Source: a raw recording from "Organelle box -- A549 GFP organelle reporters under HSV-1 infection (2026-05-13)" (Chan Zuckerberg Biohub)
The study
Live A549 human lung adenocarcinoma cells, each well carrying one GFP-tagged organelle marker (eight markers in all), are left uninfected or infected with mCherry-tagged herpes simplex virus 1 (HSV-1) at MOI 3 and imaged on a spinning-disk confocal.

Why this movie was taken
It is one of 16 fields of infected well C4, with the EEA1 marker; 9 uninfected fields come from well D4. It was not chosen for its content. Four panels show one field: top left, GFP-EEA1 (early endosomes), maximum projection; top right, label-free phase reconstructed from brightfield, one plane; bottom left, viral mCherry, which fills infected cells, one plane; bottom right, Hoechst (DNA), one plane. Eight frames, at 0, 3, 6, 9, 12, 15, 18 and 21 h after virus was added; 0.352 µm per pixel. Limits: cells can move, divide or detach unseen between frames; the projection may not span the cells' depth; single planes miss out-of-focus material; fluorescence is reduced in size, with gamma 0.7 and fixed contrast, and bright parts can saturate; bleaching, drift and focus are uncorrected. Fields of one well may overlap and are not independent replicates.

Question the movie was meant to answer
None is stated for this field; one can ask whether, when and how the EEA1 signal, cell shape, viral mCherry and nuclear DNA stain change over 21 h after virus addition.

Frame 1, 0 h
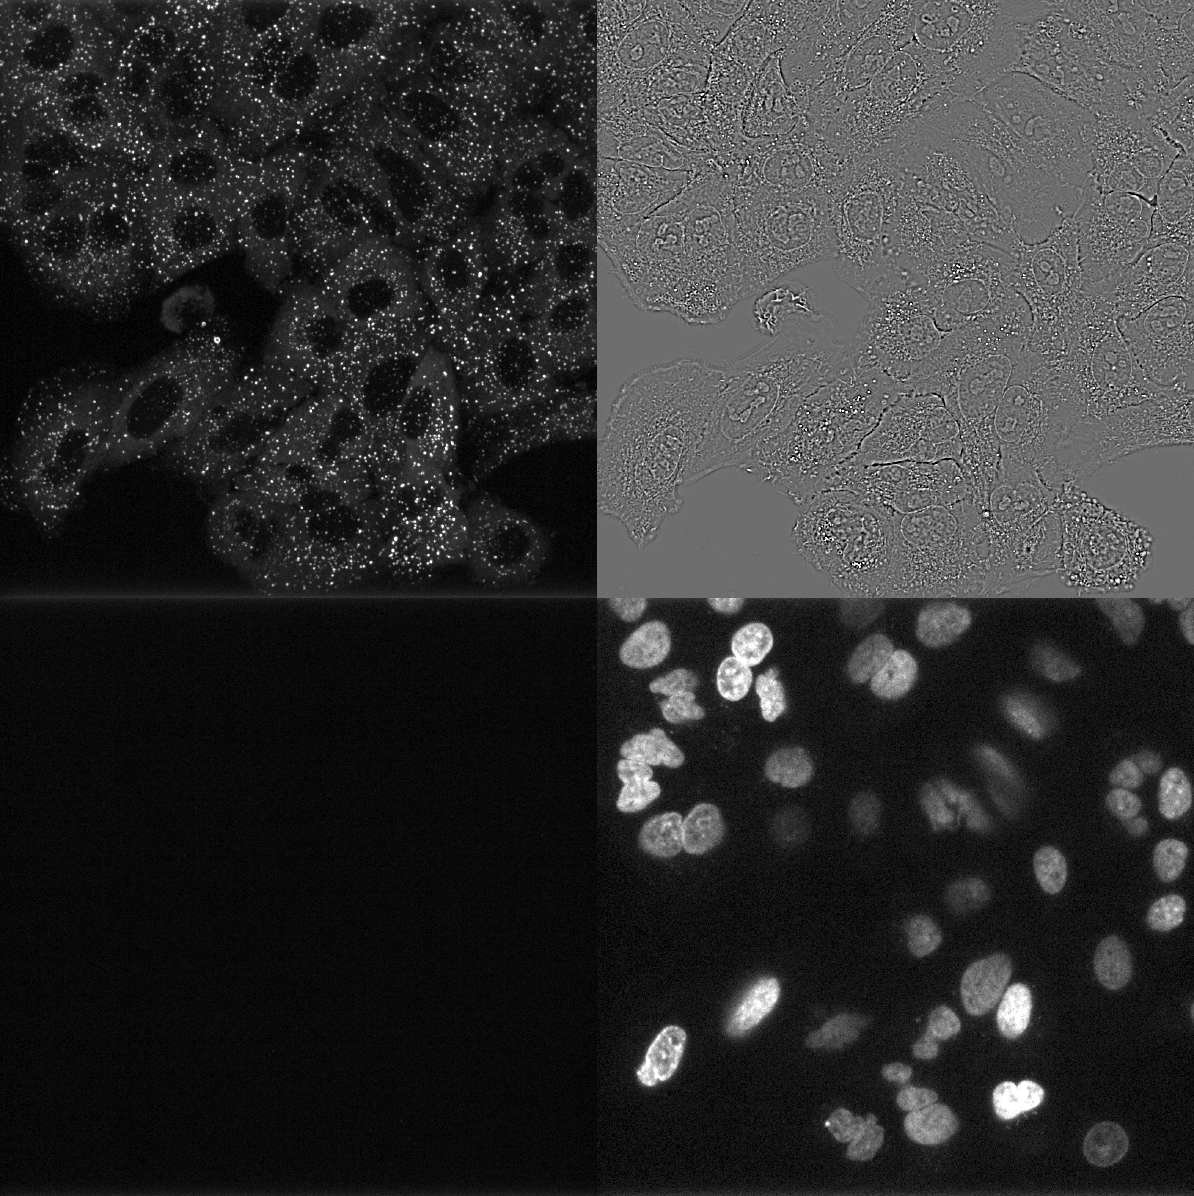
These A549 lung epithelial cells run a steady endocytic traffic: vesicles pinched from the plasma membrane fuse into early endosomes, where EEA1, recruited by Rab5 and the lipid PI3P, tethers membranes for fusion before cargo is recycled or sent on for degradation. HSV-1 must enter such a cell, by fusion at the surface or after uptake, deliver its DNA to the nucleus and take over transcription there. The experiment asks how the endosomes, cell shape and nuclei change as viral mCherry reports that takeover.

At virus addition the system looks like its own baseline. The cells are flat and spread in a nearly continuous sheet with cell-free gaps, and nucleoli are visible in many nuclei. GFP-EEA1 marks many small, separate puncta throughout the cytoplasm over a dim diffuse pool, probably unbound protein, and largely spares the nuclei. One cell near the lower edge of the sheet has larger, brighter endosomes, so cells already differ. No viral mCherry is detectable, as expected before viral gene expression; this does not show whether particles have bound. Several nuclei are already lobed or clustered and Hoechst intensity varies, partly with focus, so such shapes later cannot by themselves be blamed on infection. One small, shrunken cell or remnant sits in the gap, also predating any viral effect.

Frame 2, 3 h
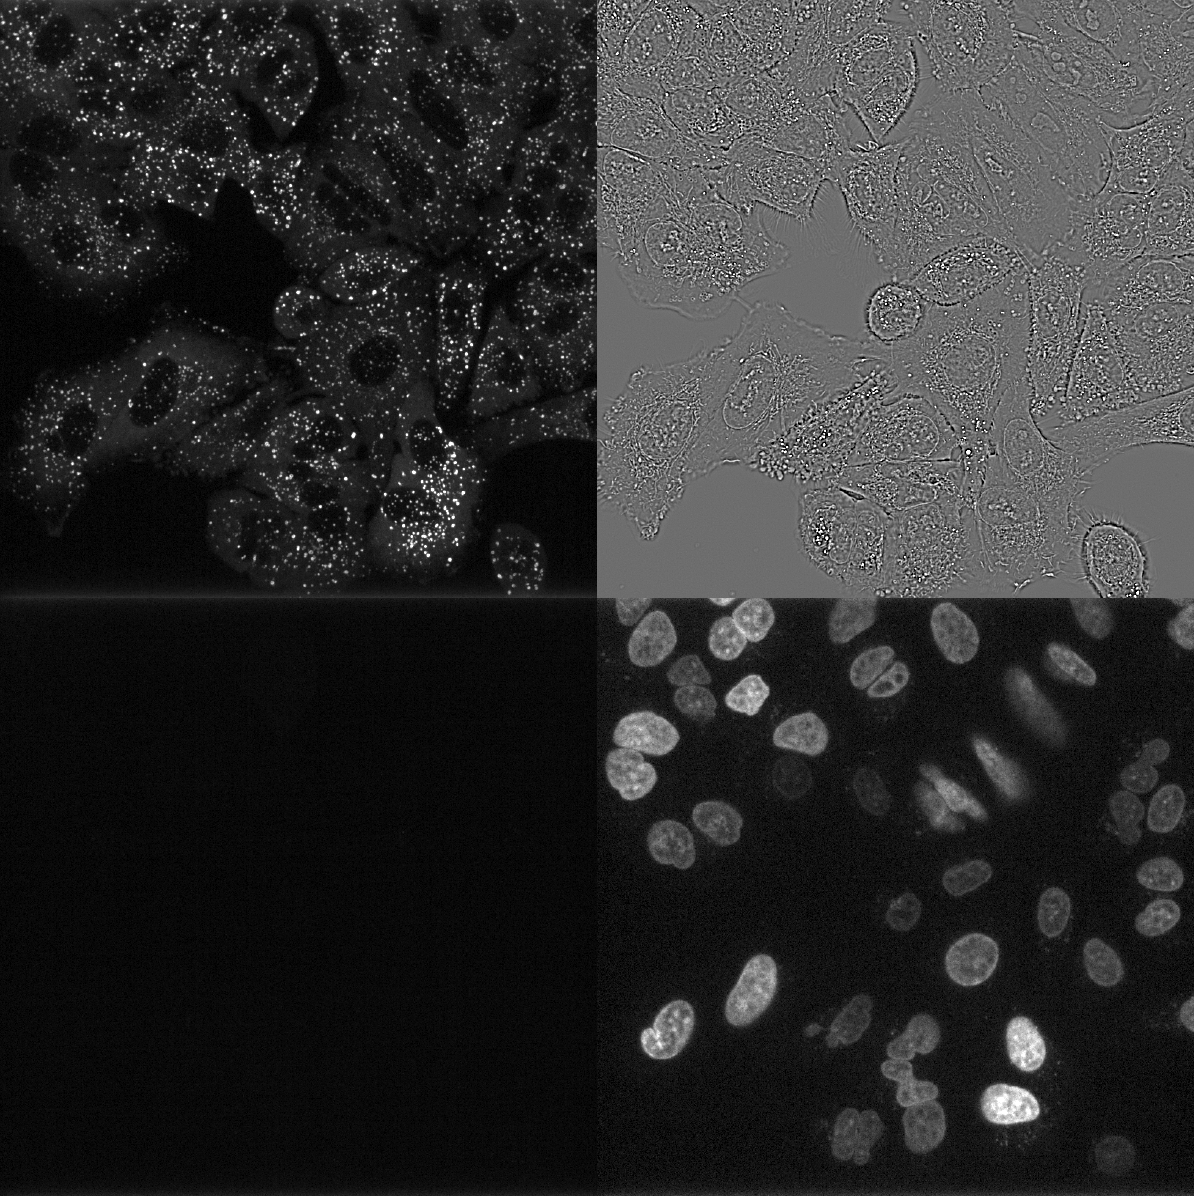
Some cells are pulling in their edges and their early endosomes look coarser, just as viral expression reaches the edge of detection. Viral mCherry is absent almost everywhere, but a barely detectable haze fills one contracted pair of cells beside a new notch in the sheet. One of that pair's nuclei already has large dark holes in its Hoechst, so viral remodelling may have begun there, although nucleoli could look similar.

The cell at the lower-right margin has shrunk from a broad, spread shape to a compact oval. Another beside the central gap has rounded up, and cells along that gap trail fine retraction fibres, probably because contraction is outpacing adhesion. The cells now cover about 78% of the field instead of 85%, while three uninfected fields gained cover over the same hours. That points to something in the infected well, virus or inoculum, rather than imaging alone, but most retracting cells show no mCherry and each condition is a single well.

Many cells have slightly larger GFP-EEA1 spots, most strongly the cell that already stood out. More endosome fusion or clustering could produce this, but so could thicker cells. Several nuclei that looked lobed are now smoother, and nucleoli show as dark holes; uninfected nuclei also look less evenly filled by 3 h, so this is probably mostly focus and movement. The shrunken remnant is no longer recognisable in the gap.

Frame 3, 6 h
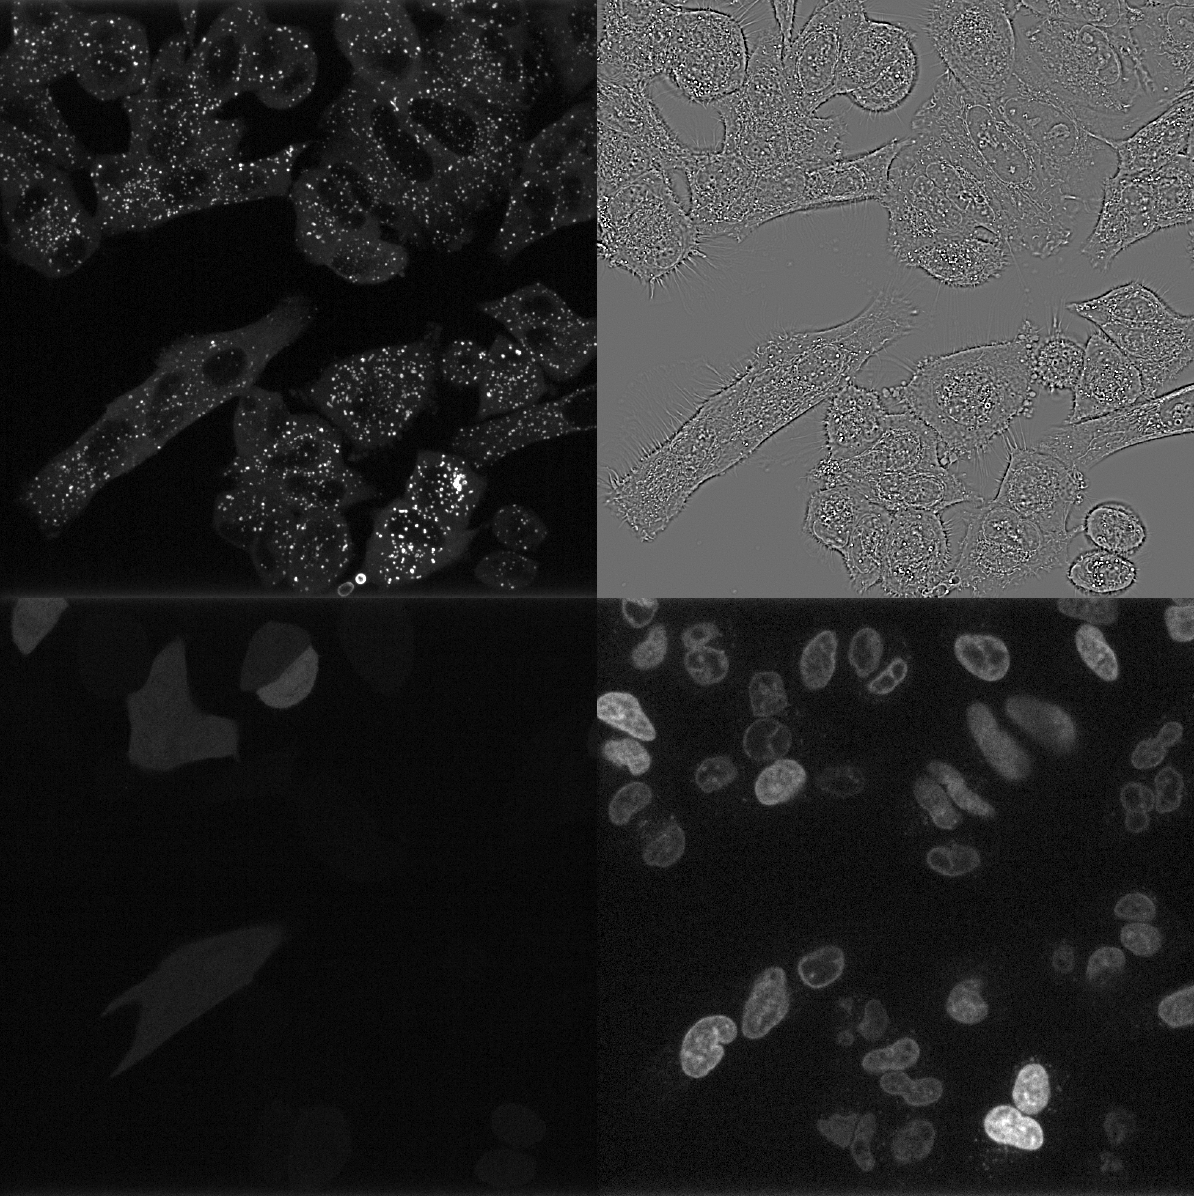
Infection now shows itself: viral mCherry is detectable over about a quarter of the cell area, most clearly in the upper left and in part of the elongated group beside the widened gap, with fainter signal elsewhere. The pair that was barely positive at 3 h now contains the brightest cell. Neighbours differ sharply, probably because they received different viral doses or began expression at different times; in other work onset varies by more than 3 h between cells (PMC5671993).

In several of the clearest mCherry cells, Hoechst is thin inside the nucleus and concentrated at its rim or in strands. This fits expanding viral replication compartments displacing host chromatin. The nucleus that already had large dark holes at 3 h belongs to that brightest cell, which suits an early start, although nucleoli may contribute. Hollow nuclei stay rare in uninfected fields.

The sheet has broken into islands as cells shorten, narrow and leave retraction fibres, and cell cover falls to about 63% while uninfected sheets hold or spread. Some retracting cells lack detectable mCherry, so contraction may precede detectable expression or have another cause.

EEA1 stays punctate in mCherry cells, but bright spots across the cell area have become about a quarter sparser, a drop not seen in uninfected fields. The two adjoining cells with the largest endosomes show no mCherry, which argues against tying that coarsening to strong viral expression. Two compact, weakly mCherry-positive cells now sit where one did, by unseen division or migration.

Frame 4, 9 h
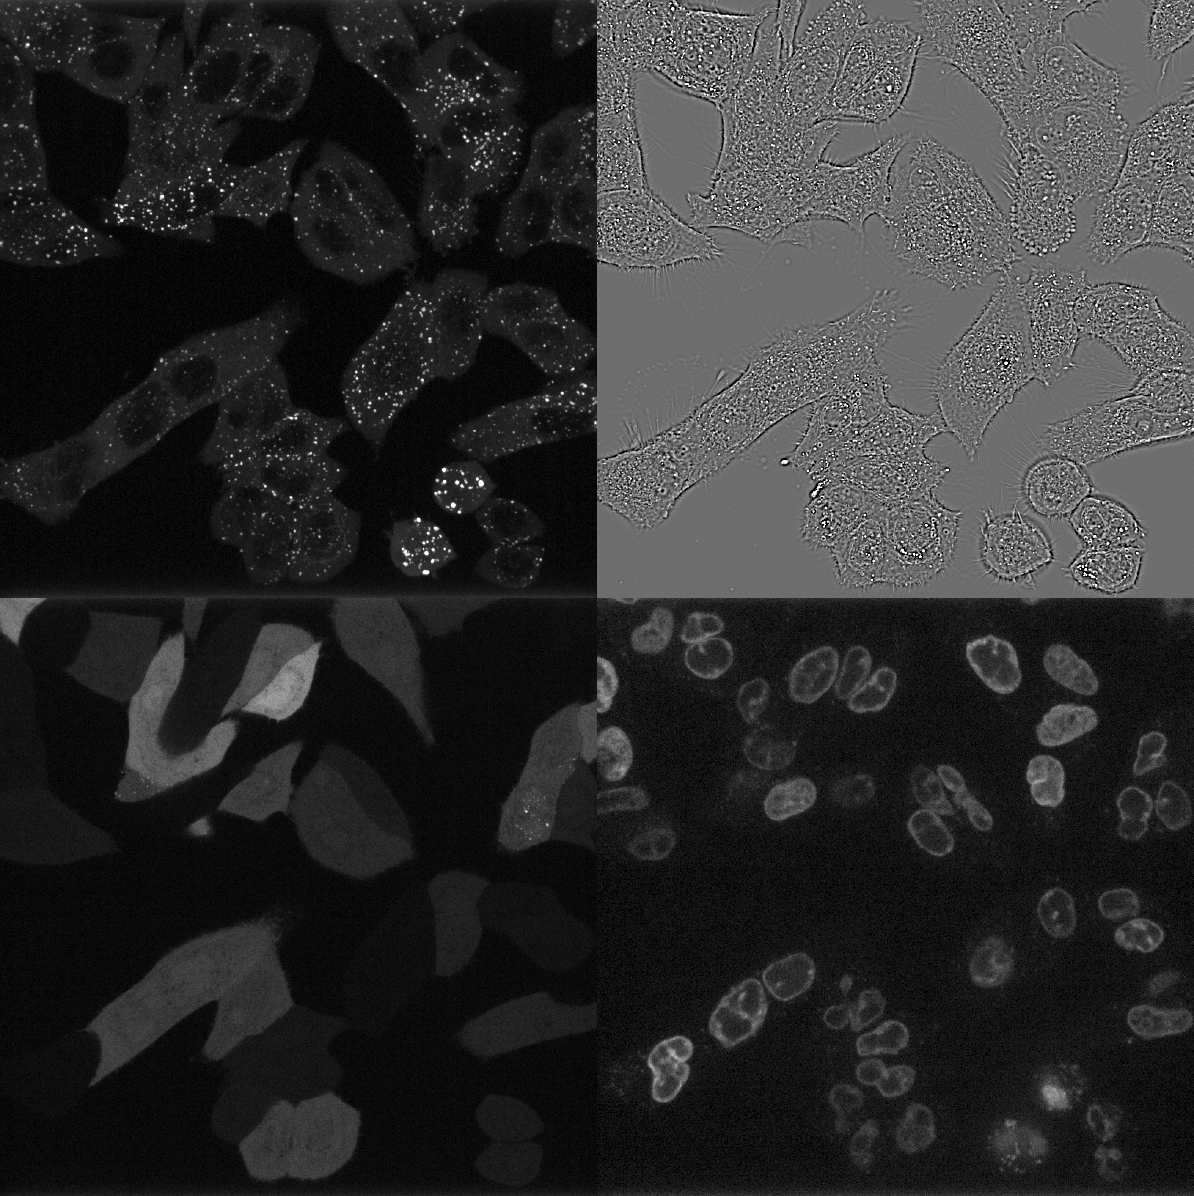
Viral gene expression has spread from about a quarter to more than four fifths of the cell area, with mCherry brighter in the early expressers and newly detectable, at graded levels, in many neighbours. After one exposure at MOI 3, this spread probably reflects unequal dose and timing more than secondary infection. In one cell at the right edge mCherry also forms specks near or over a nucleus, perhaps viral protein assemblies.

Many nuclei now have Hoechst confined to a rim and strands around dark interiors, strengthening the case for replication compartments displacing chromatin; uninfected nuclei stay filled.

Early endosomes lose EEA1 in step with viral expression. Bright EEA1 spots number about 29 per 1000 µm² where mCherry is undetectable, 14 where it is moderate and 7 to 9 where it is strong, while the diffuse EEA1 pool between them is nearly the same. The elongated group has few bright spots and an mCherry-negative group at the upper right keeps dense clusters, as that trend predicts; one moderately positive cell still has bright spots, so timing varies. EEA1 is probably leaving endosomal membranes, or the endosomes are becoming smaller; bleaching would not follow viral expression.

The two cells with the largest endosomes have both rounded up, still mCherry-negative, with blurred, clumped Hoechst. Stress or early death is possible, though rounding also moves nuclei out of plane. Several formerly compact mCherry cells have become angular again, so retraction is not one-way.

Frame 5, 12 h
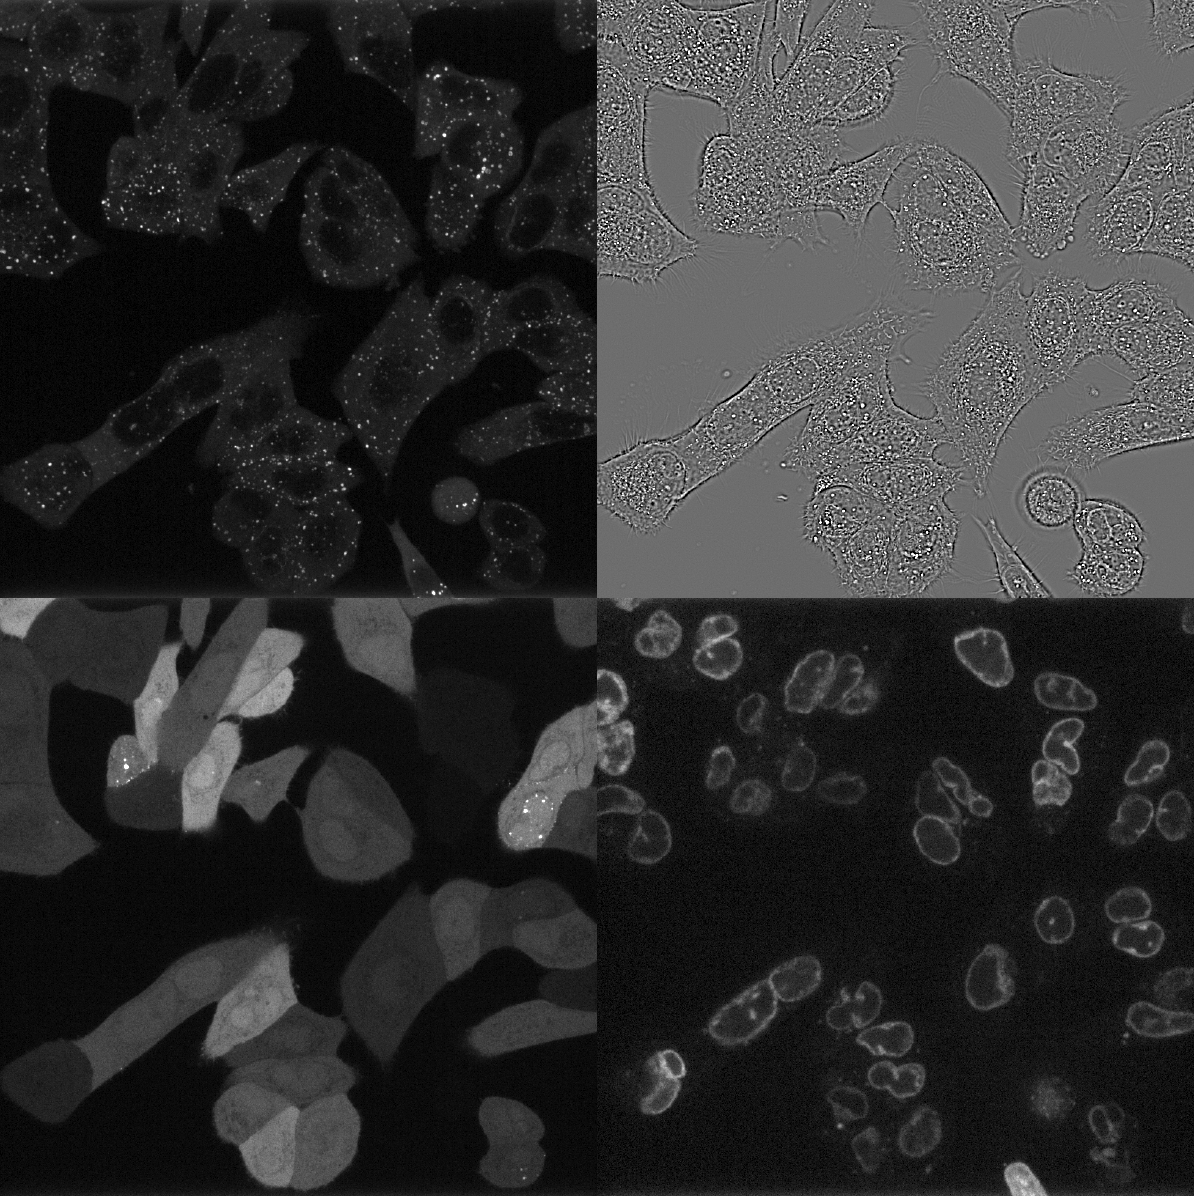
HSV-1 takeover has become nearly field-wide: mCherry is brighter and now detectable over almost all of the cell area, including the upper-right group that looked negative at 9 h, though it is very faint there. Many nuclei stand out slightly brighter than their cytoplasm, so the mCherry also enters or accumulates inside them. In the speckled cell at the right edge, the mCherry specks have become larger and brighter, mostly over or around the nucleus; a cell in the upper-left cluster and the compact lower-right pair now have specks too, consistent with growing viral assemblies.

Host chromatin is now thin and rim-bound in most nuclei, even in part of that faint upper-right group. Replication compartments may therefore expand before mCherry becomes strong, although focus contributes.

Early endosomes remain, but bright EEA1 spots have fallen to roughly half their 9 h density, while in uninfected fields imaged alike the density holds steady, so bleaching alone does not explain it. The most strongly expressing cells keep the fewest. One rounded, almost mCherry-negative cell has lost most large spots to a diffuse pool, suggesting EEA1 release or failing health. Its partner is gone; a spindle-shaped, mCherry-negative cell with a bright, filled nucleus lies nearby. If that is the partner respread, my early-death suggestion was wrong for it, but its identity is uncertain.

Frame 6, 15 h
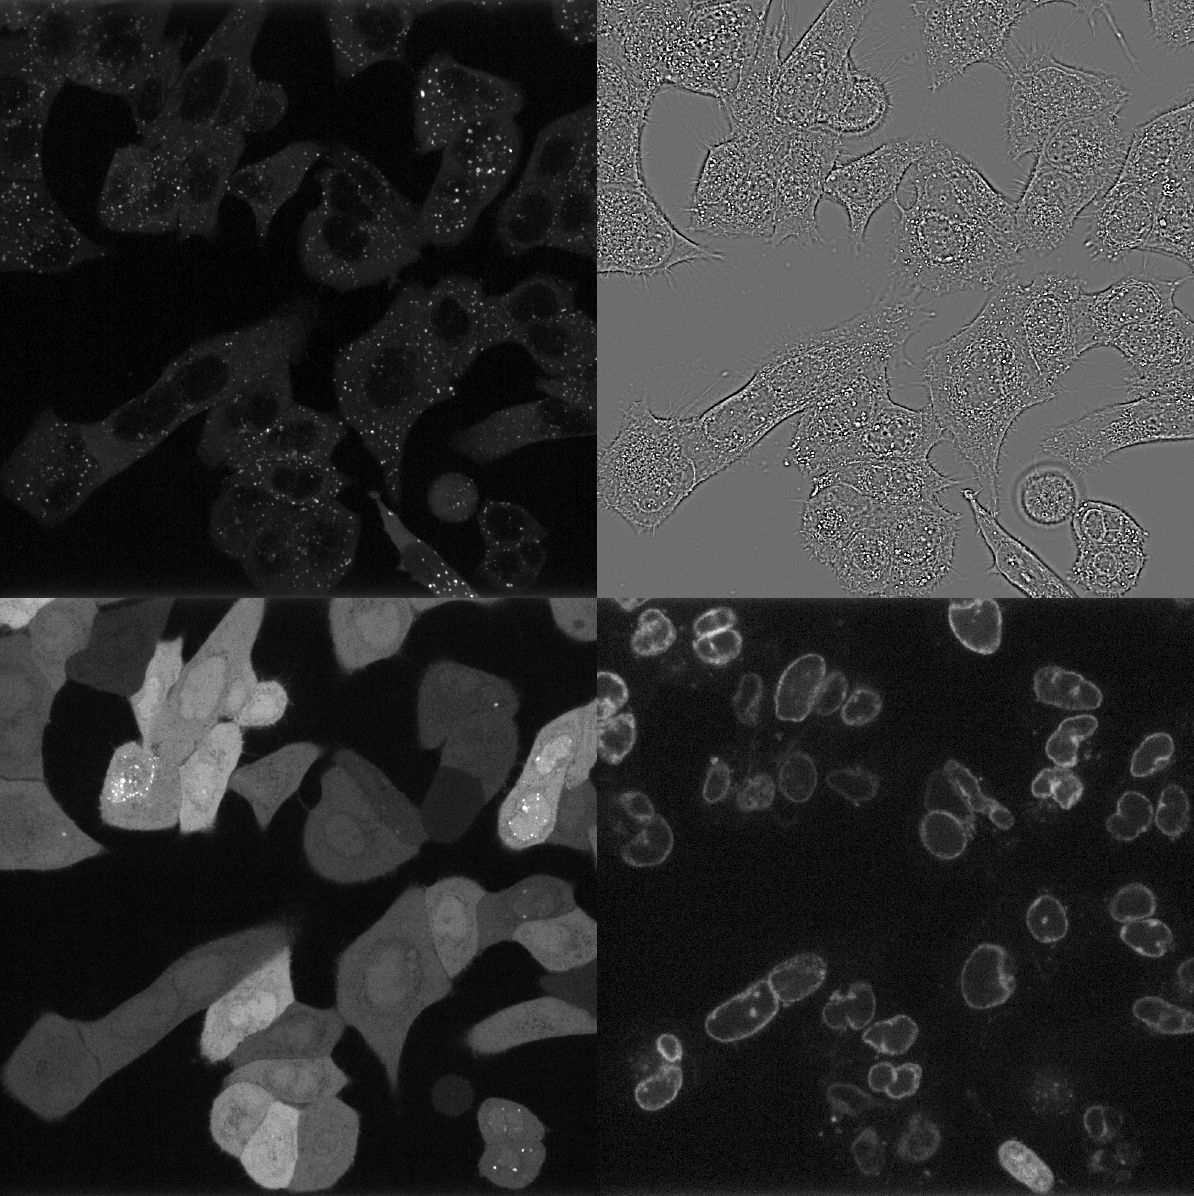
Viral expression is now levelling up: late starters are catching up while several of the brightest early cells change little. The faint upper-right group is clearly mCherry-positive, and the round cell I called negative now shows weak mCherry, so infection may have contributed to its decline.

Some levelling could come from cell fusion. In the upper-left cluster, the dim cell under the speckled one has brightened nearly fivefold in 3 h, and no border is left between them. The long cell of the same cluster has roughly doubled to match a neighbour that was twice as bright, again without a visible mCherry border. HSV-1 glycoproteins can fuse cells, and mixing would produce this, but rapid late expression could too. In the elongated group the dim end has also come level with its neighbour, yet a border is still partly visible, so there late expression is likelier.

The mCherry specks have multiplied in both of the larger speckled cells and appear in more cells, suggesting assemblies form late. Some infected nuclei are swelling: the large rim-bound nucleus of the long cell grows from about 190 to 240 µm² in cross-section. In other work HSV-1 nuclei enlarge as replication compartments expand (PMC6832731).

One bright cell in the upper-left cluster has rounded up. The spindle cell remains mCherry-negative, with a filled nucleus and large EEA1 spots, supporting a link between infection and both rim-bound chromatin and EEA1 loss. Elsewhere, EEA1 puncta persist, mostly small and dim.

